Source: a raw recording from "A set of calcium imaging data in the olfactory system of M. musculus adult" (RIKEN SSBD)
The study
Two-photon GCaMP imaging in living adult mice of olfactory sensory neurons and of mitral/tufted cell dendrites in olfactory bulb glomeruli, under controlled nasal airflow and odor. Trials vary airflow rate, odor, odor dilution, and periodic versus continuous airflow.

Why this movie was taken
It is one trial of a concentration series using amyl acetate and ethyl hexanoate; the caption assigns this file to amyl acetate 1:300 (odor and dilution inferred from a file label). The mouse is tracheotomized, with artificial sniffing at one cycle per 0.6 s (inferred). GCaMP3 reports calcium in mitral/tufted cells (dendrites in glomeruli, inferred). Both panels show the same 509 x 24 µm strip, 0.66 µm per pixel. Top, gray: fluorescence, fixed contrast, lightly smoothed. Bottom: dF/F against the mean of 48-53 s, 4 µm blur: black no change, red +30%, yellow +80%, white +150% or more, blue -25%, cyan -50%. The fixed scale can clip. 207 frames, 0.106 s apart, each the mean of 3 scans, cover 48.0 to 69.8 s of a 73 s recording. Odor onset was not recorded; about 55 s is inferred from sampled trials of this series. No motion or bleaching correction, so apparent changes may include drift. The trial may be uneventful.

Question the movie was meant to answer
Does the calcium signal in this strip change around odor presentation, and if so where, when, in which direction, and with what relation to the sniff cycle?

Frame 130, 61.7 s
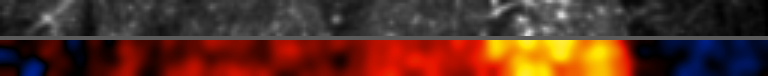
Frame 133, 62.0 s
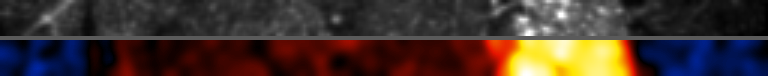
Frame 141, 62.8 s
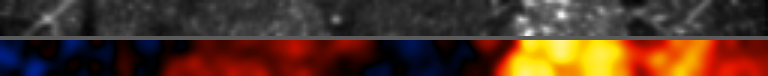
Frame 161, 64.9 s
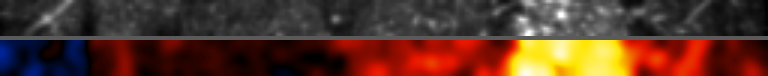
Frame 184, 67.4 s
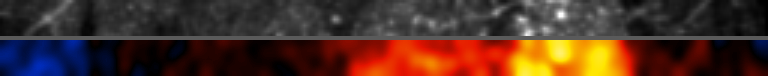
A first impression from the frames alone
After odor offset, one glomerulus-like block keeps bursting at about the opposite sniff phase while its neighbours keep their timing. Seen: during odor this block peaks with the block beyond the bright spot. At 61.1 s, when its next peak is due, it is in a trough. It then peaks once per 0.6 s, about a third to half a cycle away from the far end and dendrite side, until the end of the movie. Swings reach about 40 percentage points and fine processes brighten in place. Established: GCaMP3 decay is too short to hold this signal up for seconds, so drive must continue. Inference: after offset each inhalation may bring clean air that washes residual odor off slowly unbinding receptors, so calcium falls when it used to rise and recovers between sniffs. Inhibition at the former peak, or an afterdischarge gated by airflow, could give the same reversal. Reversal in one block alone argues against focus shift.

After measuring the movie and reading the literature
After odor, one glomerulus flips its sniff timing
In one recording, when the odor apparently stopped, one patch of mouse smell-circuit dendrites kept pulsing strongly for about eight seconds, but now between the moments when most neighbouring patches pulsed instead of together with them; the cause was not tested.

What could not be tested comes first: there is no second amyl acetate trial, no airflow or odor record, and no sensory-axon movie of this field, so repeatability and cause are open. The phase flip itself is clear in this one trial.

Amyl acetate excites three patches of mitral/tufted dendrites and suppresses tissue at the far left. The middle patch, M, rises about threefold in linearised gray and pulses with each artificial sniff, together with its neighbour B. Around frames 122-124 the left regions abruptly recover and M drops; I infer that this is odor offset.

M peaks at phase 0.88 of the 0.6 s cycle during odor and at 0.41-0.46 afterwards. It is reversed in 13 of 13 post-offset windows, against 0 of 7 during odor and 0 of 10 before; four other regions are reversed in 0 of 13. The switch takes 1.43 cycles. The early swing is about 40 points, as the first reader said. Movement at the sniff rate is under 0.08 pixel and no frames repeat. Averaging three scans per frame acts on all regions alike and cannot reverse one.

Two findings go against the claim as written. B does not keep its timing: it falls silent for about two to three seconds and returns weakly at M's reversed phase, in 8 of 13 windows, which a fixed light leak from M does not explain. And M's rhythm had already halved during odor, 27% to 14% of baseline, at unchanged phase, while B's was steady, so the change may have begun before offset.

B's decay of about 0.45 s shows the indicator cannot hold M up for seconds, so drive to M continues. Why it moves to the other half of the cycle is untested. I lean to airflow-locked inhibition acting on residual odor drive, because the left regions rebound as M first falls and respiration is known to gate mitral/tufted firing. But the cycle-by-cycle test gave no support, and glutamate imaging suggests suppression often starts in the input. Washout by clean air, the first reader's reading, is nearly as likely.

In ethyl hexanoate, same field, no region reverses (0 of 13 each), but M is not excited there, so it shows specificity only.

The nearest paper opened, PMC13066794, reports long, inverted post-odor activity across glomeruli. What is left as new is a sniff-phase reversal within one glomerulus. The likely source, Iwata et al. 2017, could not be opened and may plot this trace.

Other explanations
1. Nose-level washout (first reader), about 30%. Clean inhaled air strips residual odor; drive recovers between sniffs. For: M falls over the part of the cycle in which it rose during odor; B, the other sustained responder, returns at the same reversed phase; M fades over about 8 s. Against: F also responded to the odor but returns at its normal phase; drive seems to reach zero in each cycle, fast for slow unbinding. Axons not imaged.

2. Two opposed components summed in the tuft (for example mitral versus tufted cells, or drive plus a growing delayed input), about 15%. For: M's in-phase amplitude halves during odor at fixed phase before the flip, while B's is steady. Indicator saturation could also cause that halving, but not the flip. Cell type unmarked.

3. Odor reservoir or backflow reaching the nose at another phase, about 10%. For: B and M share the phase. Against: F and the left regions do not follow. Flow not recorded.

4. Movement, focus, pump shift, display, averaging or splicing, about 5%. Against: displacement at most 0.08 px, no duplicates, four regions hold phase in the same frames, both panels agree. Each frame averages 3 scans over 0.106 s, about 5.7 frames per sniff, so the rhythm is sampled well below the Nyquist limit; averaging acts on all regions alike and cannot reverse one. The strip is one thin plane, so out-of-plane light is not fully excluded. The excerpt ends at 69.8 of 73 s, so the end of the effect is not seen.

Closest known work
Nearest opened: PMC13066794. Mouse bulb glomeruli show OFF responses anticorrelated with ON responses and lasting many seconds. Same: long, inverted post-odor activity in mitral/tufted dendrites. Differs: there the inversion is in which glomeruli are active. Left as new: the same glomerulus staying active but reversing its sniff phase.

PMC5179112 (opened, abstract and excerpts): respiration gates optogenetically evoked mitral/tufted firing to other phases. Differs: no odor offset, no switch within a trial.

PMC8059884 (opened): diverse glutamate drive, including prolonged increases that return slowly after odor offset; little evidence for lateral inhibition. No phase reversal in passages read.

PMC6397952 (opened): cells that respond to concentration decrements; spike count, not phase.

PMC3578271 (opened): OFF responses in juxtaglomerular neurons, including to isoamyl acetate; transient.

PMC3610170 (opened) and PMC3432043 (opened): sniff-locked signals; no reversal in passages read.

Iwata et al. 2017: not opened.

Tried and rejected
Pump phase shift: four regions hold phase, 0 of 13 windows reversed. Tissue movement: at most 0.08 px cyclic displacement. Bleed-through of M into B: B/M ratio of cyclic signal is 0.05 in frames 133-152, and 0.36 cycle off M's phase, but 0.18 and in phase later, so a fixed leak does not explain B's return. Clipping or color decoding: both panels agree. Baseline choice: three polynomials, same M phase. Default offset effect: absent in the other odor. Cycle-by-cycle link between M's drop and neighbours' rise: not supported, 14 cycles.

